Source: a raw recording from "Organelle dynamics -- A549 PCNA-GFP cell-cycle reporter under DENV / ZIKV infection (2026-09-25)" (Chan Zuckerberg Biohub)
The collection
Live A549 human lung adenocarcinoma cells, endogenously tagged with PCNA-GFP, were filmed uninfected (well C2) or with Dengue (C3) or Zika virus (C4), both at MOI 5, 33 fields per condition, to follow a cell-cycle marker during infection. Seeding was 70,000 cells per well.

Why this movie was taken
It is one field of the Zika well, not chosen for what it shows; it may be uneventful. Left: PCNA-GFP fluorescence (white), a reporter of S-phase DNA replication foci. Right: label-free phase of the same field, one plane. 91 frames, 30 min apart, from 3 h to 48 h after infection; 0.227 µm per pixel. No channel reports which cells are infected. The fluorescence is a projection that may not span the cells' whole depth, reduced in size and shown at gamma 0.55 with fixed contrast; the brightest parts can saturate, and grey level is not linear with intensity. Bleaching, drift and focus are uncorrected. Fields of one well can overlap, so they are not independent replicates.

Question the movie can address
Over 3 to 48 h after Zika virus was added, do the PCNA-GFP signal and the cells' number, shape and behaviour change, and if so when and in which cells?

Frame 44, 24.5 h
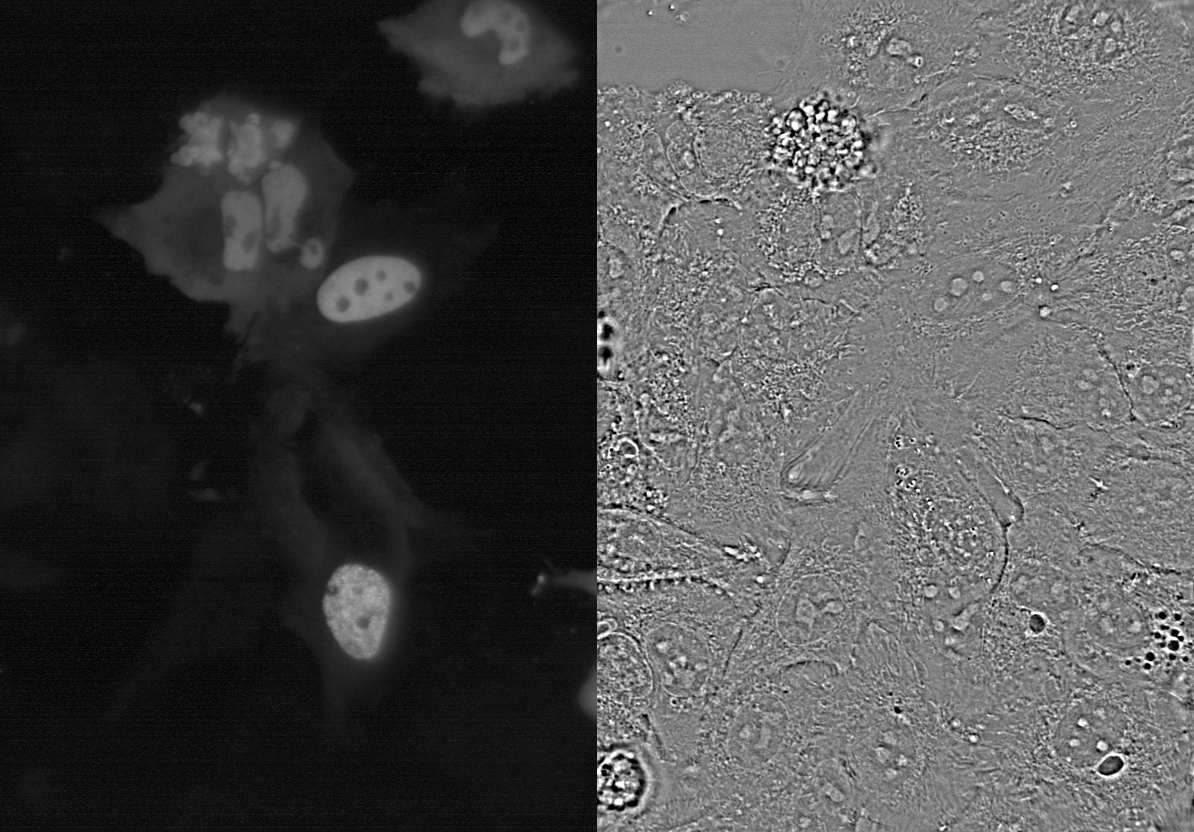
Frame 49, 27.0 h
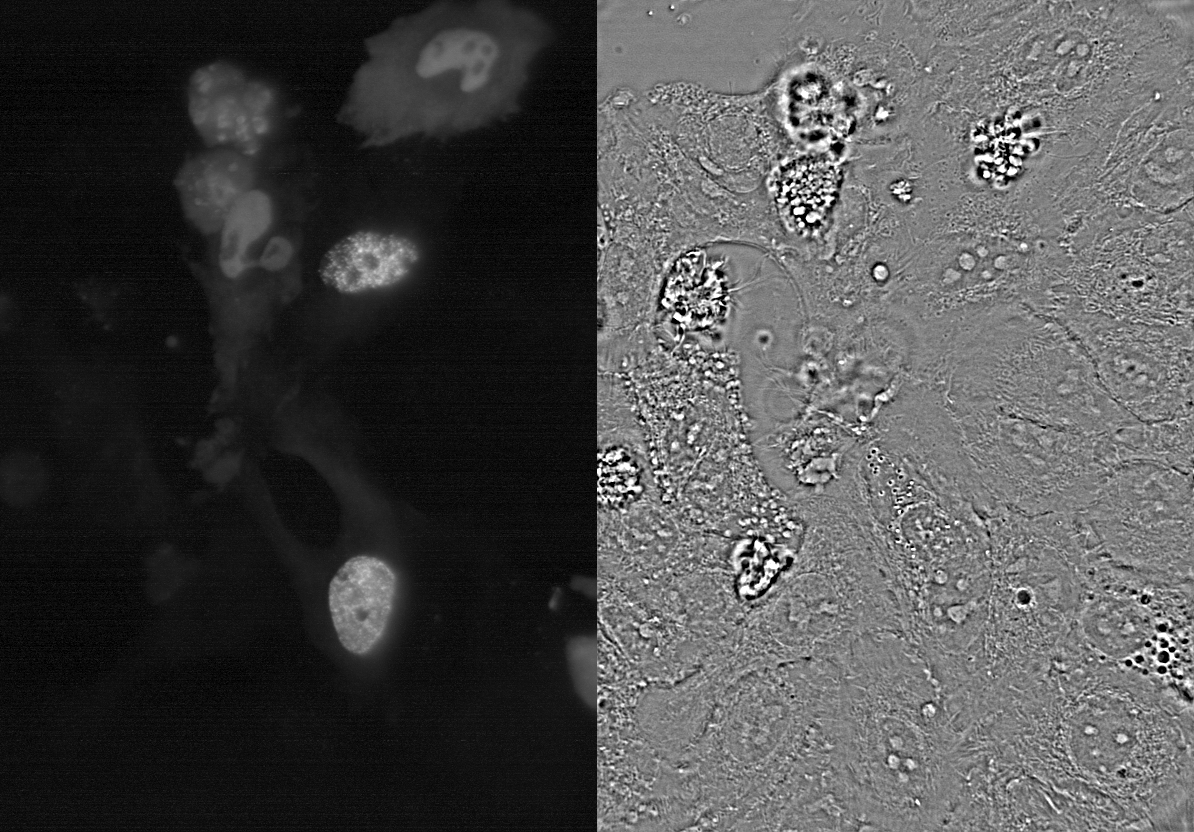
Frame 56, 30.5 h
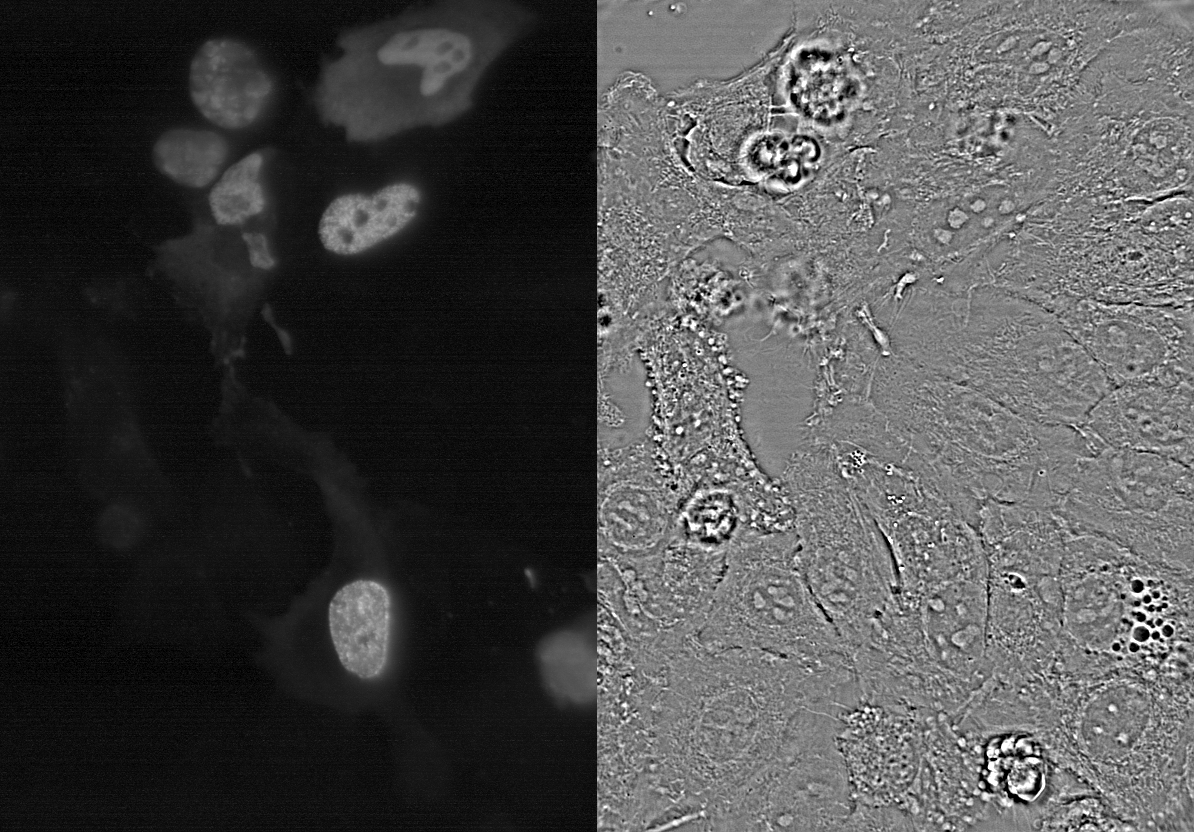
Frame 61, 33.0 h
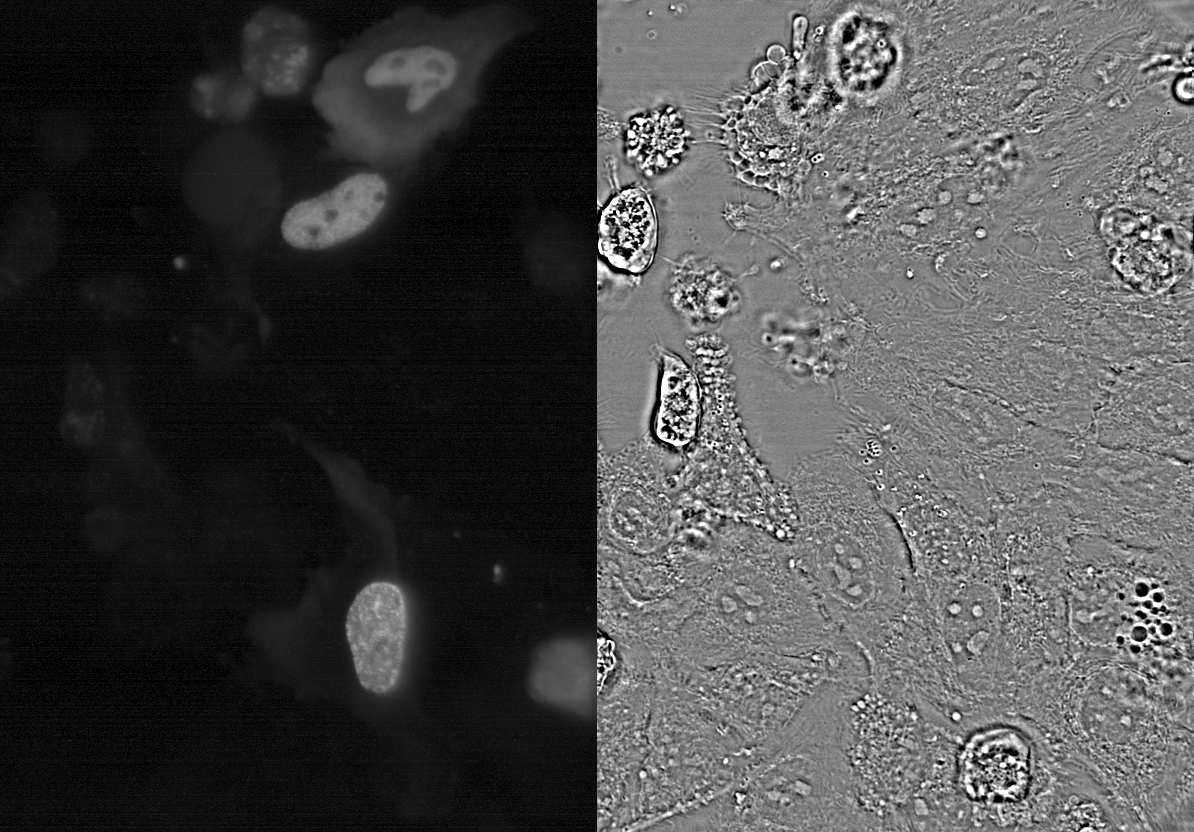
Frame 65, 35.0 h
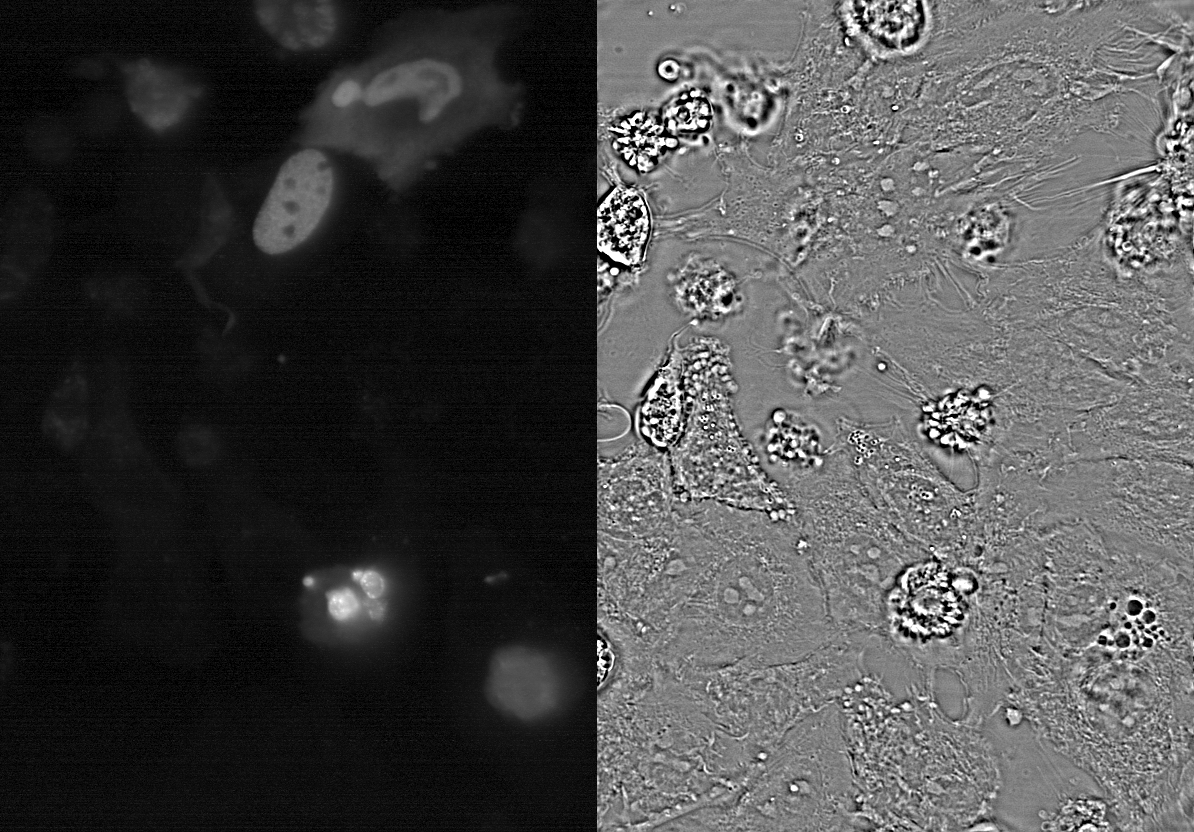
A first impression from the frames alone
Replication foci fade to near-smooth PCNA about 8 h after S entry, without a late-S pattern, shortly before apoptosis. Seen: PCNA gathers into bright foci at 27 h, becomes dense speckle by 28-30.5 h, then loses focus contrast from about 31-33 h and is almost smooth at 34-35 h. Nucleoli stay sharp, so defocus is an unlikely cause. The cell becomes a blebbed ball at 35.5 h. Known: clamps normally redistribute through rim and large late foci before unloading, as the middle and lowest cells did here. Inference: clamps left DNA before replication finished, so S-phase shutdown came before any visible death. The cause could be a checkpoint, translation shutoff or nucleotide depletion, and Zika is not identified.

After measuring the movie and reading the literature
One Zika-well cell drops replication foci before dying
In a Zika-treated culture, 1 of 19 measured lung-cell nuclei slowly lost, over about eight hours, the bright spots that mark DNA copying without reaching the normal late pattern, and then died; whether the virus caused it could not be tested.

What cannot be tested comes first: there is no EdU, DNA content, damage marker or infection label, so arrest of DNA synthesis and a viral cause are both inference.

PCNA marks where a cell copies DNA: small foci first, fine speckle in the middle, rim and large foci at the end, then abrupt clearing. As focus contrast this is a U: a spike at entry, a dip at 2-5 h, a climb. Of 15 nuclei followed to the end of S, 12 reached a strong late peak; S lasted 13-18 h in all but one dengue nucleus, 10.5 h.

The reported nucleus entered S at 26.5-27 h, spiked to 0.135 and declined to 0.044 at 35 h without rim or large foci. Its first four hours were ordinary; it separated from the rest at about 6 h. Eight hours in it was lowest of 19 nuclei, 0.051 against a next lowest of 0.088. It fragmented at 35.5 h. "Almost smooth" is slightly strong: texture stayed above brightness-matched G1.

Could the projection have produced it? Probably not wholly. The nuclear edge did not soften and most nucleolar slopes held, while a blur strong enough would have softened both. Against this, a second rim measure was 8% lower than in early S, two frames allow mild blur, and a thickness change cannot be seen in a projection.

The interpretation holds in part. Foci were lost while the cell was still spread, and two other S-phase nuclei, the sister and a dengue-well cell, kept foci until the frame before condensation, although the sister's contrast dipped in its last 1-1.5 h. So focus loss is not obligatory before death. Slow replication at unresolved sites remains possible. Total PCNA did not rise as in the others, but it had already fallen about 30% before S, so this is weak evidence for a supply problem; published A549 data also find no translation arrest with Zika.

Replication is the main weakness: 1 of 8 Zika, 0 of 10 mock and 0 of 1 dengue nuclei, and 0 of 5 other movies. The only other nucleus measured in the Zika fields that entered S after 24 h was normal. Gradual late fading occurs in mock too (track 10), so only the early timing is unusual. One Zika nucleus lost its foci briefly and recovered.

The nearest paper opened shows low-dose hydroxyurea abolishing the mid/late PCNA pattern; acute hydroxyurea dissolves foci. Zika-linked DNA damage is reported in progenitors, with an EdU panel I did not read. What remains new is one cell's slow fade before death: a sound observation, of a known kind, with an untested link to the virus.

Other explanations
1. Ordinary mid-S fine speckle with a larger free pool and slow continuing replication (about 22%). For: early course is normal, residual texture remains. Against: all 18 others are at 0.088 or more at 8 h.
2. Defocus, thickening or projection change (about 8%). For: rim gradient 8% lower than early S, mild blur not excluded at frames 61-62, nuclear area grew by about a fifth from its dip. Against: whole-nucleus edge gradient rose, most nucleolar slopes unchanged, G1 rim values matched.
3. Early apoptosis strips PCNA (about 15%, overlaps the main reading). Against: two S-phase nuclei, the sister (track 5) and one dengue nucleus, kept foci until the frame before condensation. Partly for: the sister's contrast dipped from 0.110 to 0.074-0.091 in its last 1-1.5 h.
4. A completed short S phase (under 5%). Against: 13-18 h in mock and no late foci. For: dengue track 45 left S at 10.5 h.
5. Checkpoint, p21 or nucleotide shortage: compatible, untested. High-dose HU removes PCNA in minutes, unlike this 6 h fade; low-dose HU suppresses the mid/late pattern.
6. Bleaching: would lower brightness, not band-pass over mean, apart from a small noise rise that goes the other way.

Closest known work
Nearest: PMC3447815 (opened), live endogenous PCNA in HeLa; low-dose HU gives few small diffuse foci and no nucleolar/peripheral pattern. Same: missing mid/late pattern. Differs: drug, foci persist about 15 h, no infection, no fade to death. Left as new: the slow fade to near-smooth followed by death, in one cell of a Zika well.
PMC11765805 (opened): HU dissolves PCNA foci into the free pool; minutes, drug, reversible.
PMC7366693 (opened): integrated stress response slows forks within 1 h; no PCNA imaging in passages read.
PMC10653888 (opened): A549 with ZIKV/DENV4; p-eIF2alpha at 24 h, translation arrest with DENV4 but not ZIKV.
PMC9093132 (opened at keywords only): ZIKV in neural progenitors, DNA damage, no Chk1/Chk2 activation, mitotic catastrophe. It contains an EdU pulse at 24 h whose result I did not read; it may already address DNA synthesis in infected cells.
PMC5133962 (not opened): ZIKV, p53 and genotoxic stress. PMC7349641 (not opened): p21 displaces PCNA partners.

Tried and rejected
Defocus, bleaching and saturation (maximum 226 of 255) as full causes. Apparent repeats: tracks 44, 10, 45/50 fade only after mid-S; Zika track 34 dropped to 0.052 at frame 46 and recovered to 0.226 by frame 48, then divided, while a neighbour stayed sharp, a different, reversible event. Dengue track 46 touched 0.055 once at 3.5 h and rebounded. Nucleolar scripts in checks gave invalid values and were replaced by a check. Track 49 is apoptotic debris, excluded.

